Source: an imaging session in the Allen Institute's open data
# Deep visual cortex turns down the picture while a mouse drinks

A mouse watches a photograph flash again and again. The photograph changes, the mouse licks, and a drop of water arrives. The new photograph keeps flashing, but in this session the deep excitatory cells of primary visual cortex largely stopped answering it. A second and a half after the change their responses were down to about a third. Two seconds later they were back.

Such a fall could pass for adaptation to a repeated stimulus. Yet it did not happen when the mouse missed the change, and repetition alone weakened these cells only slightly. The cells were precise about which picture was on the screen, while the strength of their answer depended on what the animal was doing. A second group of cells, mixed in among them, did most of its firing after each picture had gone.

## The circuit and the experiment

The cells lay 367 µm below the surface of primary visual cortex, probably in upper layer 5, close to layer 4. Layer 5 pyramidal cells combine input from the thalamus, the upper layers and other cortical areas, and send the result to the rest of cortex and to subcortical targets. The depth is the only evidence of layer here, and the targets of these particular cells are unknown.

The animal was a 160-day-old male, head-fixed on a running disc, whose excitatory neurons made the calcium indicator GCaMP6f. Fifty cell outlines were imaged about 11 times a second. Two overlapped their neighbours and were set aside, leaving 48. Calcium signals favour bursts, so a quiet cell may still fire single spikes. The surrounding mesh of axons and dendrites, the neuropil, also glows, and its contribution was subtracted from each cell.

For an hour, one of eight natural pictures appeared for 250 ms every 750 ms, with grey in between. A lick after a change of picture earned water, and an early lick postponed the change. About one flash in twenty-five was omitted. This was the mouse's third session with these pictures, after training on another set. Five minutes of grey screen came before and after the task, followed by ten showings of a 30-second film.

The mouse reported 181 of 216 changes, typically within 0.40 s, and five more changes came with free water. It licked on 7 of 30 sham changes and too early on 477 of 728 trials. It ran for much of the hour at about 18 cm/s and stopped to drink. Late in the task it also sat nearly still for twelve minutes, which helps to separate sitting from drinking.

## 1. Visual responses collapse for a few seconds after a reward

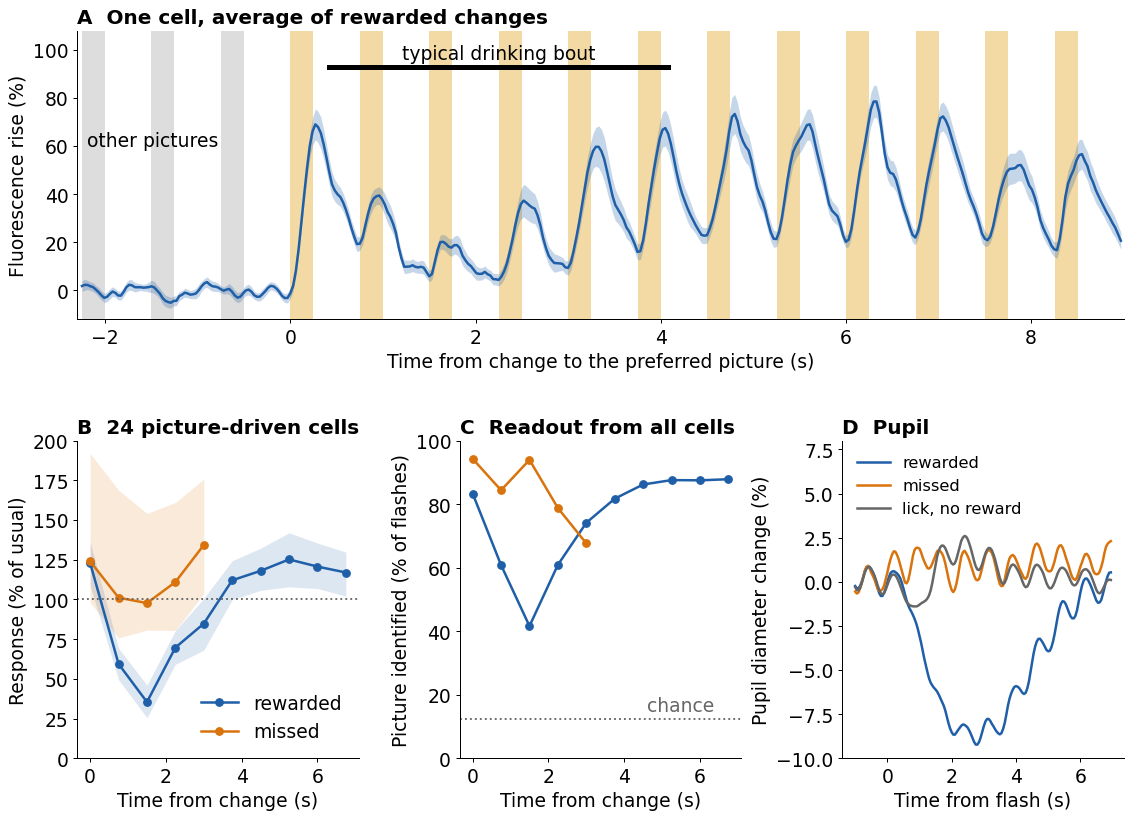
Half the cells, 24 of 48, responded clearly to the onset of at least one repeated picture. Their fluorescence was halfway to its peak a median of 130 ms after the picture appeared. These are the picture-driven cells. A cell's "usual" response below means its response to its best picture, relative to ineffective pictures, on later repeats without licking.

Panel A shows one cell across 26 rewarded changes to its best picture, and panel B shows the group. Across 186 rewards, the changed picture itself evoked 123% of the usual response. The next flash evoked 59%. The one after that, at 1.5 s, evoked 35% (95% interval 26–46%). All 24 cells were below their usual level at that moment, and 18 were below half. Responses returned to 70% at 2.25 s and passed 100% at 3.75 s. A typical drinking bout lasted 3.7 s.

The population lost information as well as amplitude. A linear readout of all 48 cells, tested on held-out trials, named the picture from a single flash 83% of the time at the change. At 1.5 s it managed 42%, and by 5 s it was back to 88% (panel C). Chance is 12.5%.

The 35 missed changes presented the same kind of sequence without the drinking. There the second and third flashes evoked 100% of the usual response, in the 18 cells that could be tested. The readout was 94% correct at 1.5 s, though as low as 68% on a later flash. Half the misses involved one picture. In the five cells preferring it, the second and third flashes evoked 47% after a reward and 143% after a miss.

Spike recordings in other mice performing this task show that reward-related modulation is mostly suppressive, and most consistently so in primary visual cortex (Frontiers in Behavioral Neuroscience, 2026, PMC13752079). In this patch the suppression reached every picture-driven cell and halved the accuracy of the readout.

## 2. The collapse resembles a brief visit to a quiet state

Drinking involves several things at once. The mouse stops, licks rapidly, and its pupil narrows, here by 9% within two to three seconds (panel D).

Responses fell almost as far between drinks during the long seated spell. The pupil was then 14% narrower than during running, and responses were 46% of their running size. They were lower in 22 of the 24 cells, and readout accuracy fell from 88% to 51%. Arousal probably mattered as well as stillness. With the disc motionless, responses were about a quarter of usual when the pupil was narrowest and half when it was widest. When running resumed, so did strong responses, which excludes a steady fading of the recording. The seated mouse still reported 24 of the 28 changes it was offered, although early licks made offers rarer.

Brief stops and casual licks did much less. After 325 unrewarded lick bouts, typically two licks against 23 in a drink, the next response was 93% of usual. These bouts briefly slowed the mouse but caused no lasting narrowing of the pupil. Flashes that arrived during unrewarded licking evoked 88%.

Running and pupil size do not explain everything. Their relation to responses outside the drinking period predicted a fall to 63%, only about half the observed loss. Lick rate, extrapolated to the fast licking of a drink, predicted 45%, so a contribution from vigorous licking remains possible. Responses also began recovering while the pupil was still narrowing.

The eye stayed open during drinking, and gaze position predicted no dip. The brain did shift by a few micrometres, and the brightest cells lost 10–24% of their resting contrast. Dips were also shallower on trials with little shift, so movement may exaggerate the effect. It is unlikely to be the main cause, although movement in depth was not measured. Equal sideways shifts away from rewards left responses at 84%. The flash-locked pulse of the neuropil, which should be less sensitive to focus, also halved, while its overall glow did not fall.

Other work links pupil dilation to activity in cholinergic and noradrenergic axons (reviewed in Frontiers in Neural Circuits, 2018, PMC5854659). Cholinergic axons in visual cortex are active during running, and stimulating them strengthens layer 5 responses (eLife, 2024, PMC11281783). One guess is that stopping to drink briefly withdraws this support, although some cholinergic neurons are active during licking for reward (eLife, 2024, PMC10942609). The loss would cost the mouse little, because the picture does not change again during those first seconds.

## 3. A sparse picture code persists when the mouse misses a change

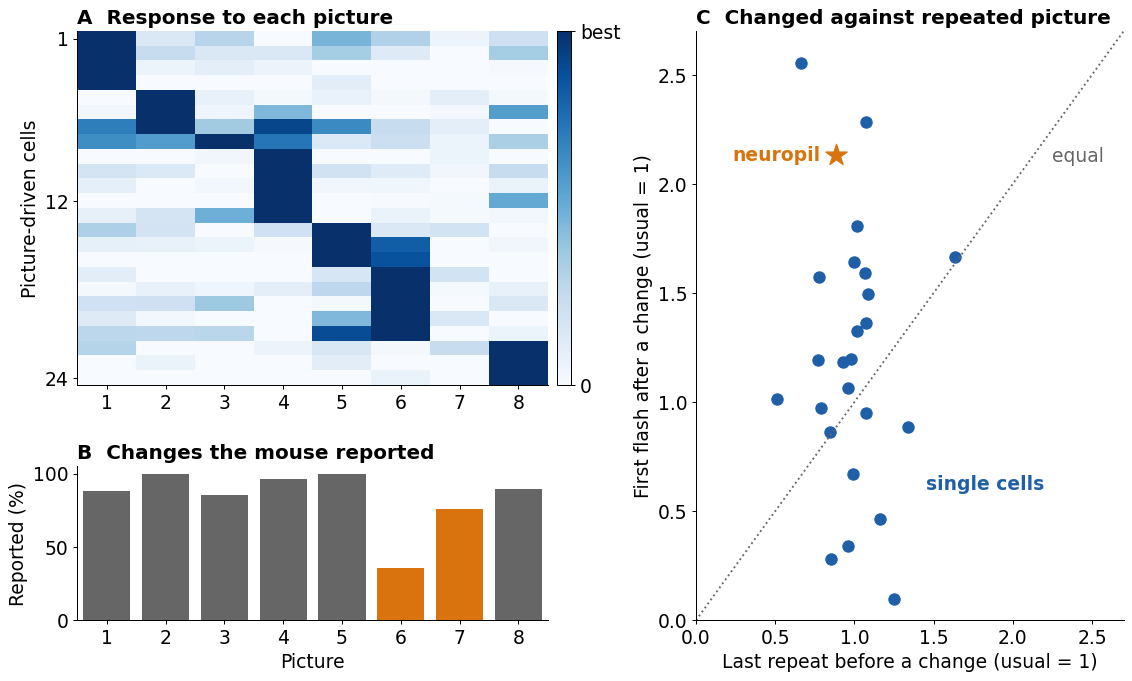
Fifteen of the 24 picture-driven cells responded to just one picture, and six responded to two (panel A). Only two cells responded to five or more. Preferences were largely stable, with 19 cells keeping the same best picture from the first third of the task to the last. During running, the median cell gave a detectable response on 48% of flashes of its best picture. The most dependable did so on 95%.

Large calcium transients, meaning rises of at least 50% above resting fluorescence, were rare and unevenly shared. The median cell produced 24 in the hour and the busiest produced 789. Five cells supplied 58% of the 3,057 total. On 58% of flashes no cell produced one. The median transient was a 75% rise, and one in a hundred exceeded 275%. This pattern fits cells that sit well below the threshold for bursting and cross it only for a closely matching input.

The mouse had a marked weakness for picture 6. It reported only 10 of 28 changes to that picture, against 91% for the other seven (panel B). Yet picture 6 drove eight cells, about as many as any picture did, and the readout named it correctly on at least 16 of the 18 missed changes. Picture 7 drove none of the 24, and only one other cell answered its arrival strongly, but the mouse reported it 76% of the time.

The misses of picture 6 therefore did not arise because its identity failed to reach this layer. The neuropil did hint at weaker drive. Changes to pictures 6 and 7, the two most often missed, evoked its two smallest responses, about three quarters and half those of the rest. Its response to picture 6 was also a quarter smaller on misses than on hits, although hits include movement. This patch sees only part of the screen, and the decision presumably draws on a much wider area.

## 4. The neuropil announces a change more clearly than the cells do

A changed picture is expected to evoke a larger response than a repeated one. The neuropil behaved that way. Its response to a change was 2.4 times its response to the preceding repeat (star in panel C). The ratio was still 2.0 on missed changes, so it did not need a lick or a reward.

The picture-driven cell bodies averaged only 1.2 times, which was not reliably different from no increase. This figure allows for calcium left over from the previous flash, and ranged from 1.1 to 1.4 with the decay time assumed. A measure that emphasises abrupt rises gave 1.8 for the whole population and over 2 for best pictures, so the size of the difference from the neuropil is uncertain.

The average hid opposite behaviours. One cell reliably doubled its response at a change. Two others did the reverse, giving only 8% and 33% as much to the first appearance of their best picture as to a late repeat. They needed about five seconds to reach full strength. One of them was the busiest cell in the field. Their weak first response came before any water arrived, although the drinking dip probably slowed their later growth.

Repetition did wear responses down, but slowly. In long runs of one picture with the mouse running, responses fell from 120% of usual at 5–8 s to 93% at 18–30 s.

The neuropil pools processes from many cells, including cells in other layers. One guess is that it carries strongly adapting input, and that inhibition recruited by the same input cancels much of the surge before these cell bodies fire. A large enough surge of inhibition could also explain the two cells that ignore a first appearance. Inhibitory cells were not recorded.

## 5. Many cells fire in the gaps between pictures

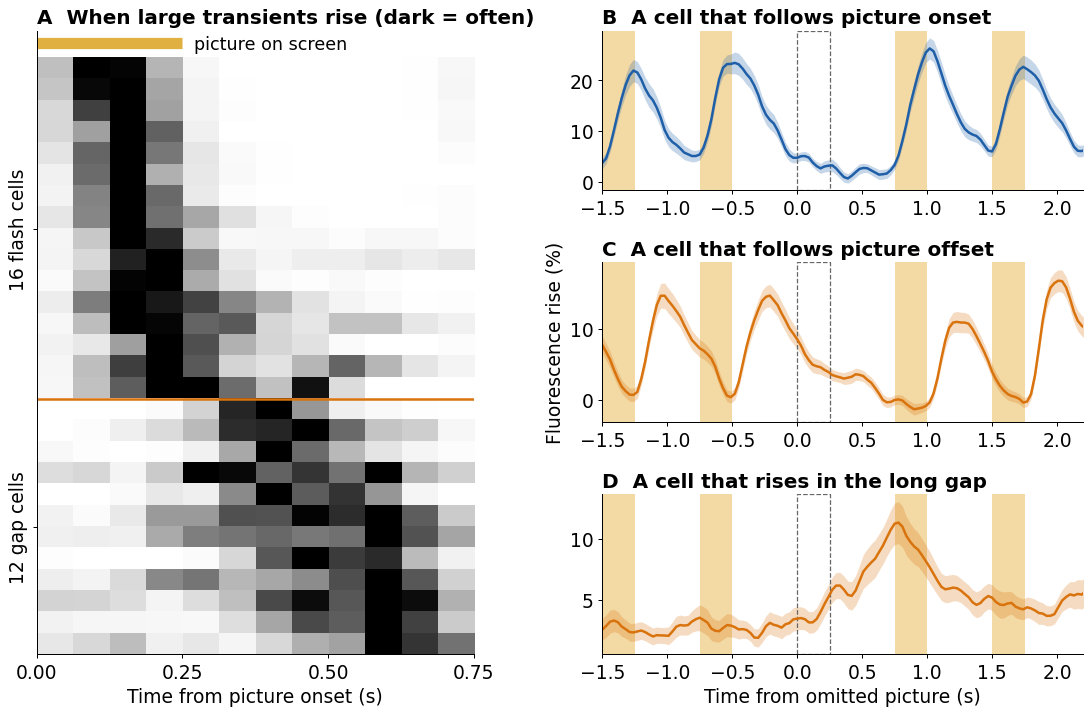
Twenty-eight cells produced at least 15 large transients during the task, enough to judge their timing (panel A). Sixteen were flash cells, all members of the picture-driven group, with transients rising on average 0.12–0.29 s after picture onset. The other twelve were gap cells. Their transients rose on average at 0.39–0.63 s, when the screen was grey again, though four cells were only loosely timed. None of the twelve had a clear onset response to a repeated picture. Gap cells made up about 40% of the active cells at higher and lower thresholds too.

Gap cells still carried information about the pictures. Eleven of the twelve fired at different rates depending on which picture was being repeated. One produced 10.7 transients a minute during runs of picture 7, against 1.5–3.7 during the others and 2–4 on a blank screen. This cell answered the arrival of picture 7 and then stayed active through flash and gap alike.

Three gap cells were tightly locked to picture offset, reaching half their rise 110–180 ms after the picture vanished. Two of them answered seven or all eight pictures, far more than most onset cells, while the third answered just one. When a flash was omitted, the offset response disappeared with it (panel C). It therefore followed a real stimulus and was not an internally timed rhythm.

The groups also differed on the long grey screens. Flash cells fell from an average of 2.3 transients a minute in the task to 0.2, although the mouse ran hard throughout. Gap cells barely changed on average, from 1.0 to 0.85, though three of them supplied two thirds of that activity. Both groups fell quiet during drinking. At 1.5 s after a rewarded change, gap cells produced 5 transients where 27 were expected, and flash cells produced 12 where 95 were expected.

Omissions excited only two of the 48 cells reliably. Their average fluorescence climbed through the lengthened gap until the next picture arrived (panel D), but the average came from sizeable responses on just 4% and 10% of omissions. Flash cells produced 2 of their 2,243 transients in omitted slots, against 88 expected from an even spread.

Spike recordings in this task show visual cortical firing ramping through an omission, with no distinct response at the moment the picture was due (Science Advances, 2025, PMC12094227). Some gap cells here may likewise be spontaneously active neurons that each flash inhibits and then releases. The picture-selective ones need something more, such as a rebound from selective inhibition or input that responds to the removal of local contrast.

## 6. A film wakes the cells that the task left quiet

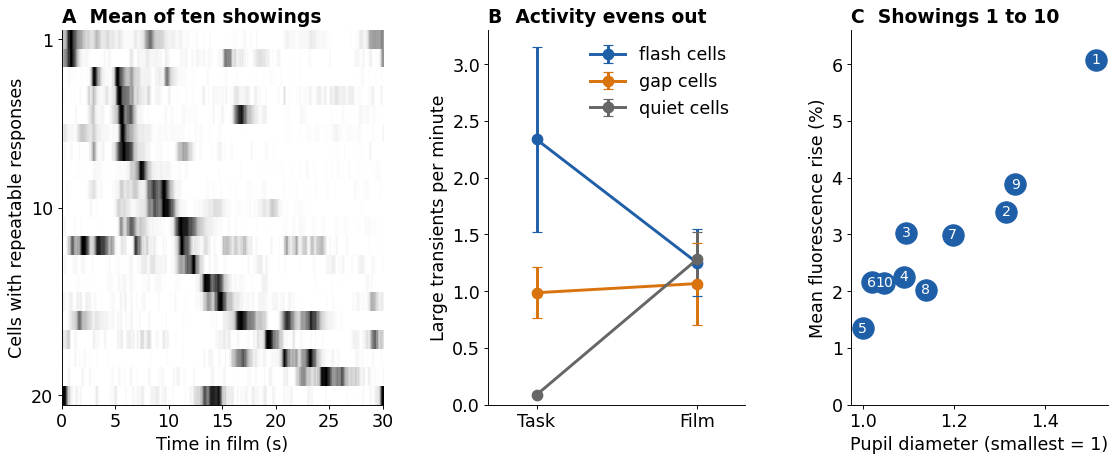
The remaining twenty cells produced fewer than 15 large transients in the whole task, although eight had small, consistent picture responses. During the film their average rate rose from 0.09 to 1.3 a minute, equalling the flash and gap cells (panel B). With smaller transients counted, the rise was about fourfold. One cell produced no large transient in the hour of pictures and 19 in five minutes of film. The quiet cells had stayed below 0.2 a minute on the grey screen just before, so a gradual shift of focus is an unlikely explanation.

A cell's transient rate in the task did not predict its rate in the film (rank correlation −0.04). Cells silent in both were probably never outlined, which would lower this correlation and exaggerate the awakening. Twenty cells followed the film repeatably, each strongly active for a median of 1.9 s out of 30 (panel A). They included 11 of the 20 quiet cells, 7 of the 16 flash cells and only 2 of the 12 gap cells. The likeliest reason for the quiet cells' silence is that eight still pictures rarely contained the shapes or motion they needed.

Arousal seemed to matter here too, with no water on offer and the mouse mostly stationary. Across the ten showings, population activity tracked pupil diameter with a rank correlation of 0.84, or 0.78 without the first showing (panel C). The median repeatable cell responded about twice as strongly on its three widest-pupil showings as on its three narrowest. The ninth showing, when the pupil widened again, was the second strongest, so habituation cannot be the whole explanation.

## 7. Neighbours are nearly independent

Flash-to-flash fluctuations were only weakly shared. The mean correlation between two cells was 0.03, rising to 0.04 for cells within about 50 µm. Cells with the same best picture correlated more, at 0.13, while that picture drove them. Even so, they resembled each other in the film hardly more than other pairs did (0.07 against 0.05).

Across all 48 cells, the similarity of picture preferences fell from 0.12 for close neighbours to about zero beyond 200 µm. This trend was not reliable among the 24 clearly driven cells and was absent in the film. Leftover neuropil signal in weakly responding cells could account for it. The result agrees with the intermingled arrangement of preferences known in mouse visual cortex. Two cells may favour the same photograph because of quite different features within it.

## What this session suggests

This is one plane in one mouse, and it misses cells too silent to be outlined. Within that sample, the picture largely determined which cells fired, some during the flash and others after it. Their output then varied two- to threefold with the animal's state, during drinking, during sitting and during a film. That scaling was at least as large as the average effect on these cells of a picture change, the very event the mouse was working to detect.

